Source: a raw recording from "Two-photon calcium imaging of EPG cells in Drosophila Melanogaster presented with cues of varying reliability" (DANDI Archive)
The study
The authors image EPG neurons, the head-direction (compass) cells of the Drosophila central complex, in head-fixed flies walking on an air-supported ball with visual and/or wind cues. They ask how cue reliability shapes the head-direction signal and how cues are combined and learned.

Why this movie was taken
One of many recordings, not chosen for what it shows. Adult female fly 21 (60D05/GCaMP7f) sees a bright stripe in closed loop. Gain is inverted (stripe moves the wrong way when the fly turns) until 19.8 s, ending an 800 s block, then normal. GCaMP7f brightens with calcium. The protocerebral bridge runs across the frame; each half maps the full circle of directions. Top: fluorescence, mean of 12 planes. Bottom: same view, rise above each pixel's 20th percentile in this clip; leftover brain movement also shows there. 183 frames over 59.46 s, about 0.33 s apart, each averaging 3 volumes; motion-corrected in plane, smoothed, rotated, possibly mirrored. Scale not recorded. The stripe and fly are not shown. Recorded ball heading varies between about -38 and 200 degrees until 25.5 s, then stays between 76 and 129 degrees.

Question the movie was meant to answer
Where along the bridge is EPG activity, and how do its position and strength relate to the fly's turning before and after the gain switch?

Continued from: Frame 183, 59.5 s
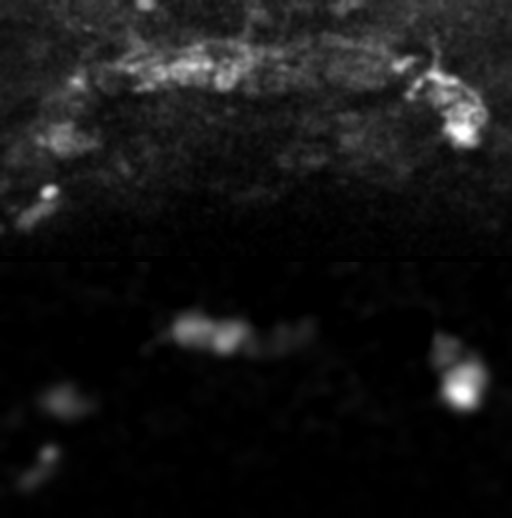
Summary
The fly's compass is a ring network that keeps one bump of EPG activity, which axons report once in each half of the bridge. From other work, recurrent excitation sustains the bump, inhibition confines it, PEN neurons shift it during turns and visual ring neurons tie it to landmarks.

GCaMP7f shows matched shifts in both halves through most of the clip. Under inverted gain, the bump swings repeatedly by up to about 100 degrees between 0 and 7 s. It broadens and nearly dissolves around 9.1 s, re-forms across the map's seam by 9.5 s, passes to the opposite side through a disordered, twin-peaked state near 11.1–11.4 s, and crosses nearly half the ring back between 11.8 and 12.4 s. From 12.4 to 19.9 s it stays near the seam, shifting by up to two glomeruli. It holds there for about four seconds after the switch, then swings about 160 degrees between 23.8 and 25.2 s. It holds until 28.4 s and rocks slowly until about 42 s. From 42 to 55 s it swings to and fro about every two seconds, sharp at one end and broad at the other, then moves toward the seam by 56.2 s.

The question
The movie answers this partly. Position is clear: EPG activity lies midway along each half at 0.0 s, at the seam from 12.4 to 23.8 s, and mainly in the medial part of the left half and the right lateral tip at 37.6 and 59.5 s. Before and after the switch, rising ball heading carries the bump the same way, laterally on the left and toward the midline on the right. Every recorded heading change of 20 degrees or more between successive samples under inverted gain, eight in all, fits this direction. The bump therefore followed the fly's own turning, not the inverted stripe, with an apparent slope near 0.85 both from 0 to 9 s and from 12.4 to 25.5 s. The switch brings no immediate jump or collapse. The offset between bump and heading is not fixed: it changes by roughly 100 degrees around the disordered period at 9–12.4 s, again after about 25.5 s, and late in the clip. Strength does not track turning: summed calcium is unrelated to the change in recorded heading. It depends more on position, being highest with the bump lateral on the left and midway on the right, and lowest near the seam, before and after the switch. Uneven GCaMP7f or sampling of the glomeruli could produce that. Heading every 1.5 s is too sparse to time fast swings.

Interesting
1. Under 800 s of inverted gain this compass still turned with the fly. In four other flies of the dataset under inverted gain, two bumps moved in the turning direction and two in the stripe direction, while informative normal-gain stretches mostly gave the turning direction. Flies may differ in how strongly the stripe captures the compass. Confidence is moderate, since there are few heading samples. Test: relate bump and heading velocity at full rate across whole blocks and all flies.

2. The offset change at 9–12.4 s accompanies spread and twin-peaked activity, with little net change in recorded heading. Conflicting stripe and self-motion drives may have let the bump dissolve and re-form elsewhere. Confidence is low to moderate, because a fast turn between samples could contribute. Test: check full-rate heading at that moment, and count such events under both gains.

3. From 42 to 55 s the bump swings by roughly 50–100 degrees about every two seconds, while recorded heading mostly stays near 110. Calcium is mostly redistributed and much less often lost. Fast alternating turns, or a compass wavering between inputs, could cause it. Confidence is low on the cause. Test: full-rate heading, and the same fly in darkness.

4. A small structure beyond the left lateral end brightens whenever the bump sits near the seam, without brain movement to explain it. It is probably heading-tuned neurites or an outermost glomerulus. Confidence is moderate for tuning and low for identity. Test: trace its anatomy.

